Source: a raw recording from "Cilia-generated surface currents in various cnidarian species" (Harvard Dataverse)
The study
The authors applied fluorescent beads to live cnidarians of many groups (corals, anemones, corallimorpharians, zoanthids, octocorals, hydrozoans and medusa-forming groups) and filmed them to look for cilia-driven water movement along the body surface. There are usually three specimens or colonies per species; no treatments or controls are recorded.

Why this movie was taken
It is specimen #2 of three of Pseudocorynactis sp., a corallimorpharian (a skeleton-free polyp with knob-tipped tentacles around an oral disc), one entry in the cross-species survey. A concentrated suspension of 63-75 µm beads was applied at an unrecorded time. Beads are the bright dots, clumps or clouds, and discs when out of focus. Cilia are not labelled and no tissue stain is recorded; tissue and background tints depend on the lighting. Single magnified colour view under red fluorescence lighting, orientation unknown, about 10 µm/pixel (inferred). 300 frames, 0.1668 s apart, covering 7.0-56.9 s of a 114 s video; one frame in 5 kept, margins cropped. Beads can also move by sinking, leftover flow or the animal's own movements, and can stick in mucus; whole-view shifts and focus or brightness changes can come from the camera or operator.

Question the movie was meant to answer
Do beads move along the surface of this animal and, if so, where, in which direction and how fast, and can that be separated from other causes of movement?

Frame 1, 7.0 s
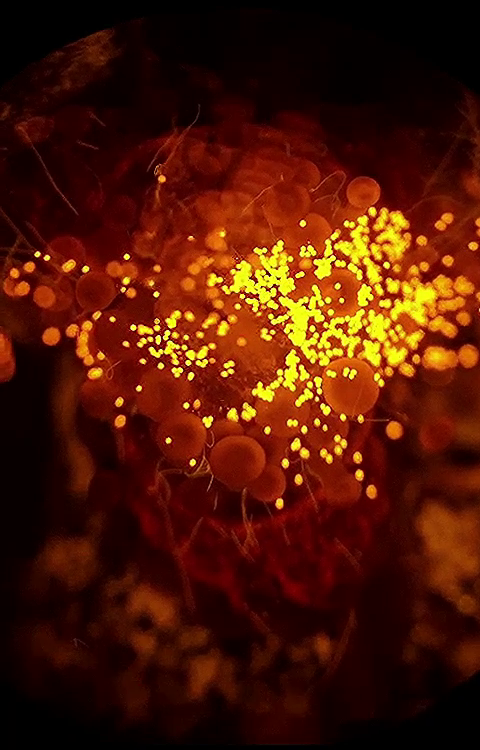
This is a *Pseudocorynactis* polyp, a soft, skeleton-free predator whose tentacles end in globular acrospheres encircling and dotting an oral disc with a central mouth. In corallimorpharians generally, acrospheres are packed with stinging and adhesive capsules (nematocysts and spirocysts) that hold prey. Muscles and hydrostatic pressure then bend the tentacles toward the mouth. In many cnidarians, the epidermis also carries cilia and secretes mucus, and together these can move particles to the mouth or sweep sediment off the disc. The beads test for such transport here; the cilia themselves cannot be seen.

The polyp is open, with many smooth, rounded acrospheres held out around the disc, the larger ones roughly 0.5-0.6 mm across at the inferred scale. The beads lie unevenly: dense clumps and short chains cover one side of the disc and the spaces between tentacles, while the central mound, probably the mouth region, holds few and most acrospheres carry only a handful. The clumping suggests mucus binding, but a concentrated suspension could also settle this way. Thin filaments among the tentacles may be mucus strands or attached fibres. One frame cannot reveal flow, so this bead pattern is the baseline: ciliary transport should carry beads along the tissue in a consistent direction while nearby acrospheres stay still.

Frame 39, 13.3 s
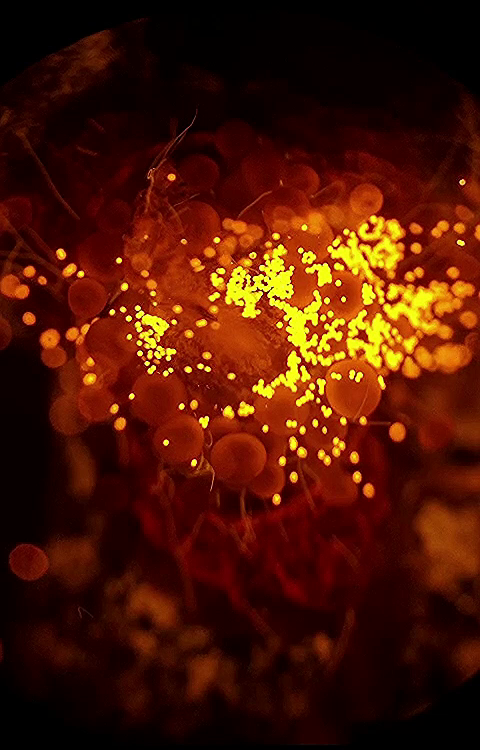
Loose beads are travelling over the disc on both sides of the central mound, at speeds its tissue does not share. On the sparse side, most of the patch heads away from the presumed mouth toward the tentacle bases, single beads covering 0.2-0.45 mm at 0.06-0.10 mm/s, so the patch tightens and its mouthward side empties. A minority move the opposite way at similar speed and others circle within the patch, so this is not a simple one-way sweep. On the other side, beads from the mound and from the gap beside it travel 0.3-0.4 mm and converge on the mound-facing edge of a dense clump, which itself stays nearly in place.

Nearby acrospheres shift by only about 0.05 mm and the rock not at all, so neither a view shift nor tissue carriage explains this. Neighbours crossing in opposite directions also argue against disc contraction or one mucus sheet gathering the beads. Currents close to the tissue, probably ciliary and perhaps recirculating, fit best; an eddy of leftover flow remains possible. Large blurred discs drifting beside and above the crown are beads still suspended in the water, so no tentacle movement is evident.

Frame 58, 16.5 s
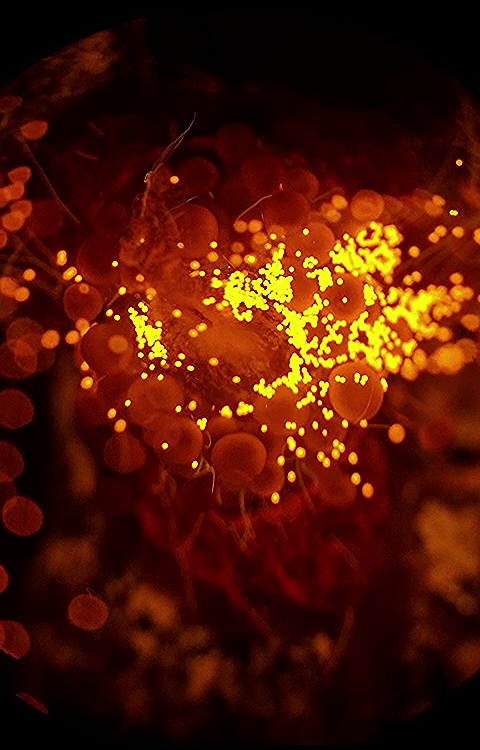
The water over the polyp and the beads on its disc are moving differently. Large, translucent discs enter beside the crown and drift together, inward and down past the polyp, at about 0.15-0.25 mm/s. Some pass over acrospheres without displacing them, so they are defocused beads still suspended above the animal.

On the disc, the sparse-side patch keeps tightening into a narrow band along the tentacle bases. Its outer edge barely moves, while stragglers on its mouthward side travel about 0.2 mm outward to join it. A few beads inside the band still move mouthward by about 0.1 mm, so the band is a gathering place for moving beads rather than a raft pushed as one piece. The overlying drift runs roughly opposite to the stragglers, so it is unlikely to push them directly, although a near-surface return current could. Outward ciliary transport ending against the acrospheres, with mucus or a slack zone of flow holding beads there, fits best. On the other side, the beads gathered at the mound-facing edge of the dense clump have joined it; the clumps themselves shift only slightly.

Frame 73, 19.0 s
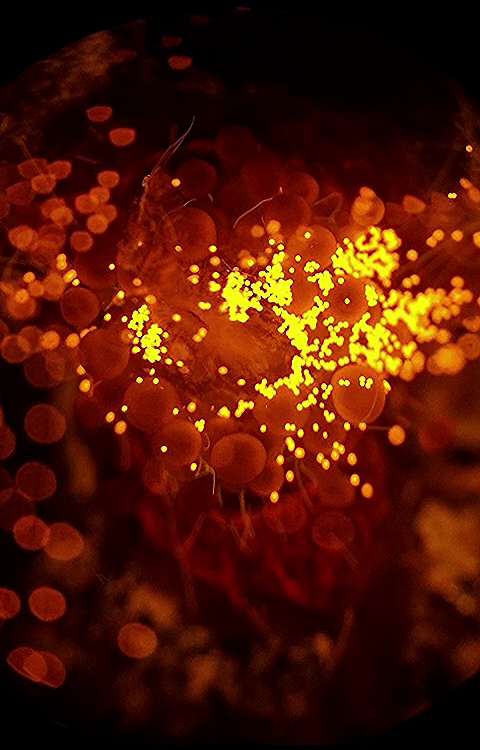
The water beside the polyp is still moving in bulk, while surface transport on the disc has slowed to a few loose beads. A fresh group of suspended beads crosses toward the upper tentacles at about 0.35 mm/s, keeping its spacing, while beads lower down travel obliquely at about 0.15-0.25 mm/s. This sheared stream continues past the acrospheres well out of focus, so residual flow from bead application, perhaps with sinking, explains it better than cilia on this animal. No acrosphere visibly bends to seize beads.

On the sparse side, the band at the tentacle bases hardly advances as a whole, but stragglers on its mouthward side still close in by 0.10-0.15 mm. Neighbouring acrospheres shift by only about 0.03 mm, so these beads do move relative to the tissue. One loose bead at the foot of the mound travels about 0.13 mm the other way, away from the band. Beads already in the band may be jammed against the acrospheres or held in mucus, while near-surface currents, probably ciliary, still act on those that are free. The dense clumps remain in place, consistent with trapping.

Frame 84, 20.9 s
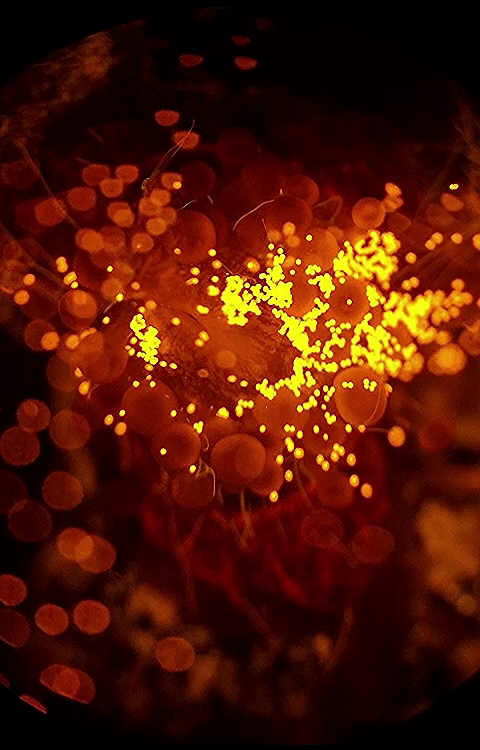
The polyp's bound beads and the water above it remain decoupled: the stream keeps moving while the clumps and band stay almost in place. The suspended group sweeps over the upper tentacles at about 0.35 mm/s, still holding its spacing, and beads below the crown drift at about 0.15-0.2 mm/s. One large blurred bead crosses above the disc at about 0.25 mm/s, and a smaller, less blurred one at only about 0.1 mm/s, so the stream probably slows toward the tissue. Fine filaments beside the upper acrosphere barely bend as beads pass.

Free beads near the tissue are still travelling. One loose bead slides 0.12 mm off the foot of the mound in 1.8 s (about 0.07 mm/s), and a straggler moves about 0.1 mm outward to meet the band, while acrospheres shift only 0.02-0.03 mm. Outward transport has therefore become sparse rather than stopped, probably because most beads are now stuck in the band or clumps, where mucus or tissue contact could hold them. No acrosphere visibly reaches or bends, so passing beads elicit no evident capture response.

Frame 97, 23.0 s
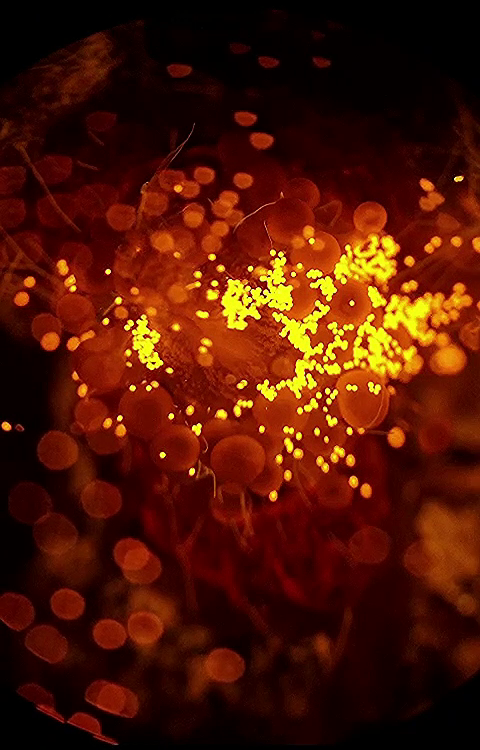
The disc is holding most of its beads still, but loose ones continue to travel over it. The bead that left the foot of the mound moves another 0.11 mm outward and stops against a bead already at rest. At the lower end of the sparse-side band, one bead leaves and slides about 0.18 mm along the tentacle bases at about 0.08 mm/s, and a second nearby moves about 0.13 mm the same way. Acrospheres and clumps shift by only about 0.03 mm meanwhile, so these beads move relative to the tissue. The contrast between travelling and resting beads fits currents close to the surface, probably ciliary, acting on beads that mucus or contact does not hold.

The overlying water is also still moving: suspended beads cross the upper tentacles at about 0.35 mm/s and those beside and below the crown at 0.15-0.25 mm/s. A blurred bead continues over the disc at about 0.25 mm/s without slowing or turning, so it probably rides well above the tissue. Fine filaments and acrospheres show no clear response, which suggests leftover bulk flow rather than feeding.

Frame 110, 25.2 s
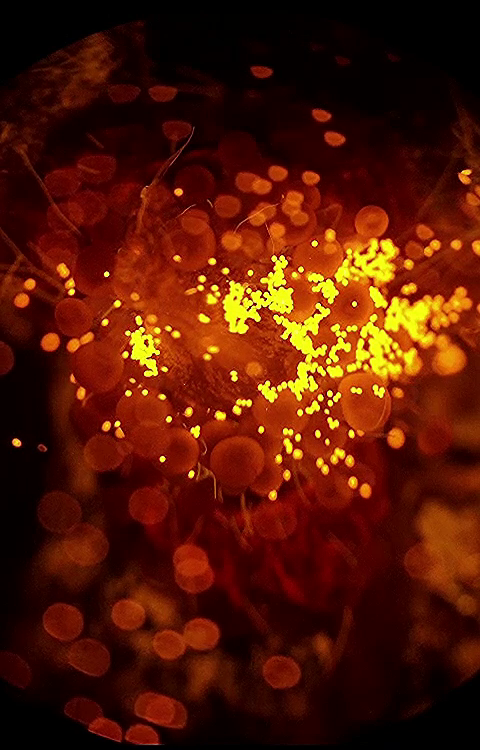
The polyp is flexing very slightly, and loose beads on its disc now move in both directions. The band, neighbouring acrospheres and dense clump all shift by about 0.03-0.05 mm toward the lower crown, while the large acrospheres there barely move; a slow change in disc shape would fit, and the shift is near the resolution limit.

Against this, the bead that had slid outward from the mound's foot reverses: together with the bead it had met, it starts back toward the mound, about 0.1 mm by the end. At the same time a bead released from the band continues outward along the tentacle bases by about 0.14 mm (0.06 mm/s), and another leaves the band by about 0.16 mm. Reversal beside still tissue is not what rolling down a slope or a one-way sweep would give; a recirculating near-surface current, probably ciliary, fits better.

The water continues independently: suspended beads pass the upper tentacles at 0.3-0.4 mm/s and those below at about 0.2-0.25 mm/s, now nearly parallel to each other, and another blurred bead crosses the disc at about 0.25 mm/s. No capture response is evident.

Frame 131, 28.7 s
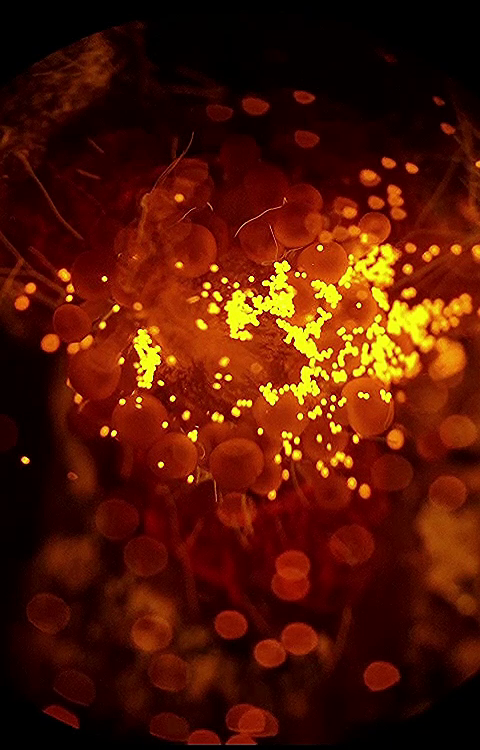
The polyp's tissue is flexing slowly, while loose beads move over it faster and in opposing directions. The band shifts about 0.1 mm toward the lower crown and narrows; acrospheres, the dense clump and an upper filament move the same way by about 0.05 mm, and the lowest acrospheres hardly at all. This is probably slow muscular or hydrostatic reshaping, with the band partly squeezed by a bending fold.

The loose beads do progress separately. The pair at the mound's foot runs mouthward by about 0.2 mm in 2 s (about 0.1 mm/s), then turns outward again. A bead on the mound slides off it by about 0.3 mm, speeding up to about 0.09 mm/s, and the bead released from the band reaches the lower tentacle bases. Beads that travel out, return and set out again suggest a small circulating current beside the mound, for which cilia are the likeliest motor.

Suspended beads pass above the crown at 0.3-0.35 mm/s and below it at about 0.25 mm/s. Two small, sharper beads beside the polyp travel at only 0.06-0.12 mm/s, suggesting slower water nearer the focal depth. No acrosphere visibly bends to capture anything.

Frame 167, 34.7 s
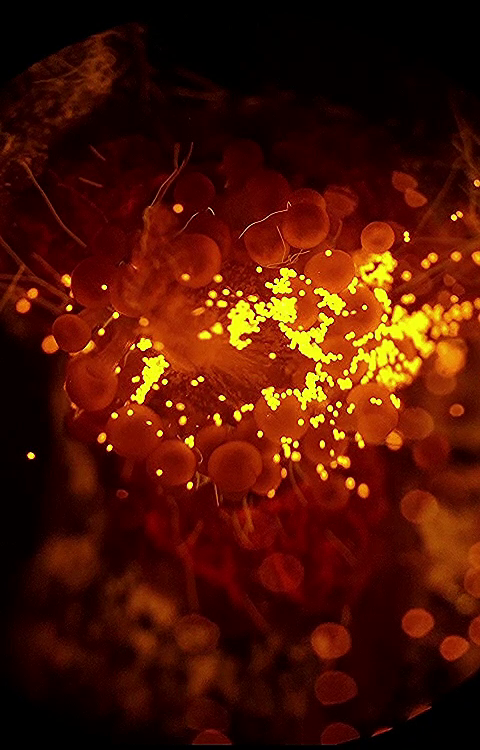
Loose beads now circulate in the pocket between the central mound, the sparse-side band and the lower tentacle bases. One bead that had slid out to the tentacle bases turns and runs mouthward 0.38 mm in about 2 s (0.17 mm/s), reaching the band beside the mound, and then turns outward again. Close beside it, a blurred bead and others travel the opposite way, up to 0.45 mm outward at 0.05-0.12 mm/s. On the mound's other flank two beads slide off by 0.3-0.5 mm toward the dense-clump side. Beads resting at the tentacle bases stay put throughout. Opposed streams side by side cannot be tissue carriage or rolling downhill; a small eddy driven by cilia fits best. In *Porites*, vortices up to 0.5 mm wide near the tissue disappear when cilia are arrested [PMC7200650].

The polyp is also reshaping its crown: an upper filament and the sparse-side acrospheres shift about 0.1 mm toward the lower crown, the lowest acrospheres by less than 0.05 mm. The band moves about 0.15 mm the same way and swings oblique, about half of it with its neighbours. Suspended beads cross below the crown at 0.25-0.3 mm/s and are thinning out. No acrosphere bends to capture them.

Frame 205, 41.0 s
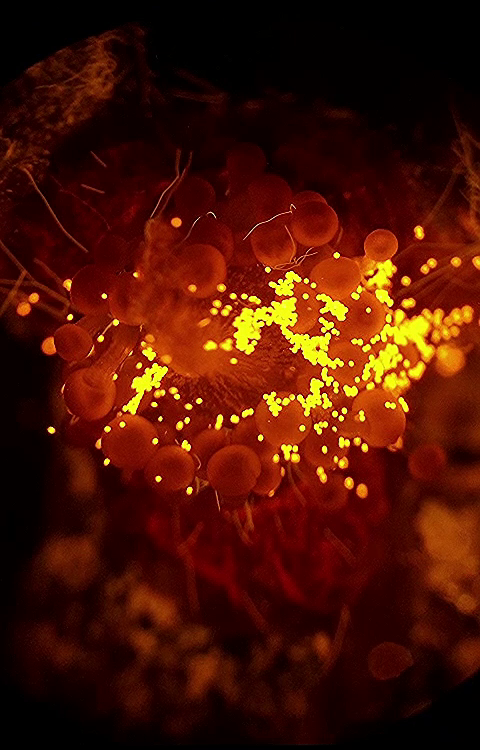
The near-surface circulation continues on both flanks of the mound while the polyp slowly flexes. On the dense-clump side, a bead that had slid off the mound stops, turns and runs mouthward about 0.4 mm in 5 s (0.08 mm/s), although the clump beside it moves only about 0.05 mm. In the pocket on the sparse side, one bead runs mouthward 0.2 mm, turns near the mound and travels 0.4 mm back to the tentacle bases at about 0.1 mm/s; a second makes a similar return. Beads resting on the lower tentacle bases do not follow. Repeated turning at the same places fits local ciliary eddies. A steady leftover current would carry beads one way, though an eddy it sheds is not excluded.

The sparse-side acrospheres and an upper filament shift another 0.1 mm or so toward the lower crown, and the surrounding rock stays still, so this is reshaping of the animal, probably muscular or hydrostatic. The band moves no farther than its neighbours.

The suspended cloud has almost passed, its last beads crossing below the crown at about 0.3 mm/s. The sharp bead beside the polyp now moves steadily toward the tentacles at about 0.06 mm/s, probably with residual flow.

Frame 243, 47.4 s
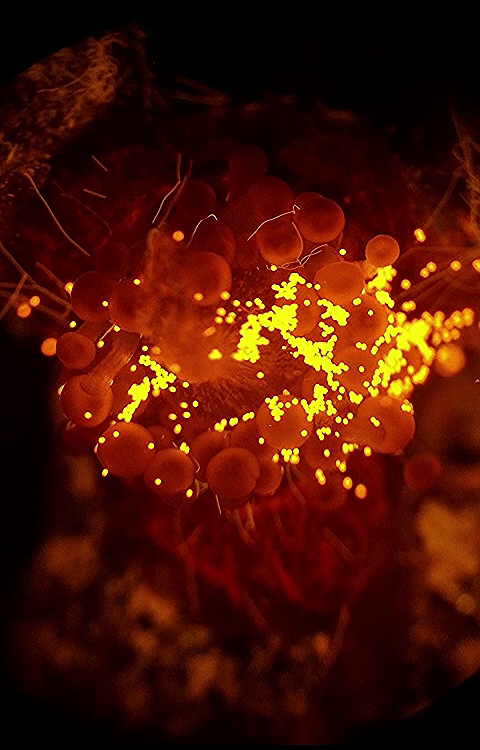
Loose beads keep shuttling between the mound and its surroundings. The bead that ran mouthward on the dense-clump side now reverses and slides about 0.3 mm back off the mound at 0.05 mm/s, while nearby tissue moves 0.04-0.1 mm; a pair of beads at the mound edge joins the clump. In the pocket on the sparse side, a bead waits near the tentacle bases, then runs about 0.3 mm mouthward at about 0.12 mm/s, turning near the mound roughly 10 s after the previous such turn, and others move outward past it. A bead that slides out, returns and slides out again is not simply rolling down the mound or being cleaned off it. A standing eddy over the disc, probably kept turning by cilia, explains both legs. Its legs in the pocket run across the direction of the overlying stream.

The sharp bead beside the polyp passes over an acrosphere at about 0.06 mm/s; the acrosphere has not caught it and shows no grasping response.

The polyp keeps flexing: acrospheres shift by up to about 0.1 mm while the rock stays fixed. The band's upper end moves about 0.2 mm toward the lower crown and bends into a hook, probably folding with the tissue.

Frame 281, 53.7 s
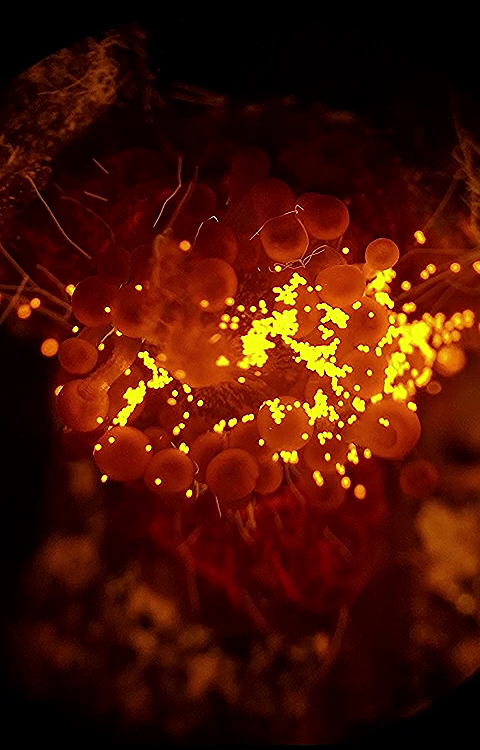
The polyp widens its crown slightly while beads go on circulating over its disc. The large sparse-side acrosphere and those beyond the dense clumps move apart, each by about 0.05 mm, and the lowest acrospheres and the rock stay put, so slow muscular or hydrostatic stretching is likelier than a view shift. The band moves slightly with its acrospheres.

The bead that had slid off the mound on the dense-clump side turns again and comes back mouthward by about 0.23 mm in 4 s (0.06-0.09 mm/s), a second return by the same bead. In the sparse-side pocket, one bead travels about 0.25 mm outward while another later runs about 0.26 mm mouthward, past beads resting at the tentacle bases. This repeated cycling is evidence against one-way cleaning, but strengthens the case for a sustained, probably ciliary, eddy. In black corals, ciliary flow typically rises toward the mouth and then spreads toward the tentacles, with vortices forming on the polyp-bearing side [PMC13319206].

The suspended stream has not quite ended: another defocused bead crosses toward the sparse-side acrospheres at about 0.35 mm/s. The sharp bead over the acrosphere slows to about 0.02 mm/s, so contact or mucus may be retarding it, with no visible grasping.

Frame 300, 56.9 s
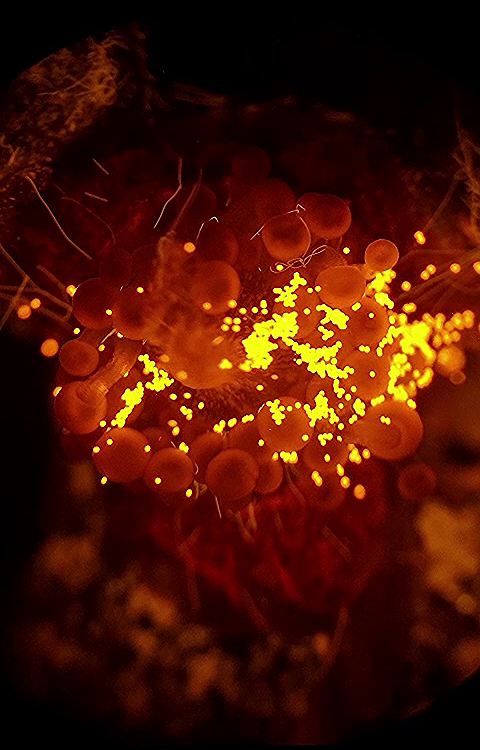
The polyp itself is nearly still, its acrospheres moving by 0.02 mm or less over most of the crown, yet loose beads keep circulating over the disc. In the sparse-side pocket two beads travel about 0.2 mm outward toward the lower tentacle bases, one of them blurred and so probably off the focal plane. Between them another runs about 0.25 mm mouthward at roughly 0.1 mm/s and then starts to turn back. On the other flank, the bead that has shuttled there sets off outward again by about 0.2 mm (0.06 mm/s), with a blurred bead moving the same way beside it.

With tissue this still, flexing cannot drive these beads, and rolling down the mound cannot bring any of them back. Neighbours moving in opposite directions also rule out a view shift and one uniform stream. A ciliary eddy on each flank of the mound is the best explanation, although cilia are not seen and a weak remnant of the overlying flow could contribute.

The band and clumps remain held, probably by mucus or contact. The bead above the upper acrosphere shifts only about 0.04 mm, suggesting attachment. No acrosphere grasps, and no stream is evident.

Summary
This *Pseudocorynactis* polyp is a soft predator that holds knobbed tentacles (acrospheres) around its oral disc. In cnidarians generally, muscle and fluid pressure shape such a body, while cilia and mucus can move particles across it. Most beads here stayed with the tissue, probably held by mucus or contact, but loose ones kept travelling near the central mound.

From 7.0 to about 19 s, a loose patch on the sparse side gathered into a band at the tentacle bases, mostly by outward movement, while beads on the other flank converged on a dense clump. Thereafter fewer beads were free, but from about 24 s to the end some ran out from the mound, turned, and came back, on both flanks. Meanwhile, mainly to about 41 s, suspended beads streamed past at 0.15-0.4 mm/s, mostly without settling, which fits leftover bulk flow. The crown flexed slowly, most clearly from about 25 s, while the rock stayed fixed and the lowest acrospheres nearly so. No acrosphere visibly grasped a bead.

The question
Yes for movement; the cause is probable, not proven. Loose beads moved relative to nearly still tissue in the ring between the central mound and the tentacle bases, at 0.05-0.12 mm/s (briefly 0.17), over paths of 0.2-0.5 mm. Direction was not simply outward: outward transport dominated at 7.0-13.3 s, but the same places later carried beads both ways, with repeated reversals (23-29 s, 30-33 s, 36-41 s, 46-57 s). One bead on the dense-clump flank went out, back, out, back and out again between about 29 and 57 s. Tissue flexing, a view shift, sinking, rolling down the mound and a one-way stream cannot give that. Small ciliary eddies beside the mound fit best; in *Porites*, eddies up to 0.5 mm vanish when cilia are arrested [PMC7200650], and another *Pseudocorynactis* specimen in this set also has beads that swing back and forth beside its mound. An eddy shed by the overlying stream is not fully excluded. Speeds rest on an inferred scale.

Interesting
1. Loose beads circulate rather than leave. Ciliary eddies could stir the water over the mouth region, helping gas exchange or giving particles repeated passes at the tissue, more than they clean the disc. Sure of the circulation, moderately sure that cilia drive it, unsure of function. Test: arrest the cilia with vanadate and see whether the loops stop; film in side view to learn whether they stand vertically or lie flat.

2. The bound beads stayed in cohesive clumps and a band that hooked and folded with the tissue (41.0, 56.9 s). Mucus may bind particles where eddies bring them to rest, making rafts that are shed later. Fairly sure of cohesion, unsure of mucus. Test: label mucus with a lectin, and film for longer.

3. Most acrospheres carried few beads and none visibly bent toward them, although beads crowded the tissue between them. Capture may need chemical cues or firmer contact; low adhesion or chance settling could also explain this. Moderately sure of the pattern, unsure of the cause. Test: offer plain and food-extract-coated beads, scoring attachment and bending.

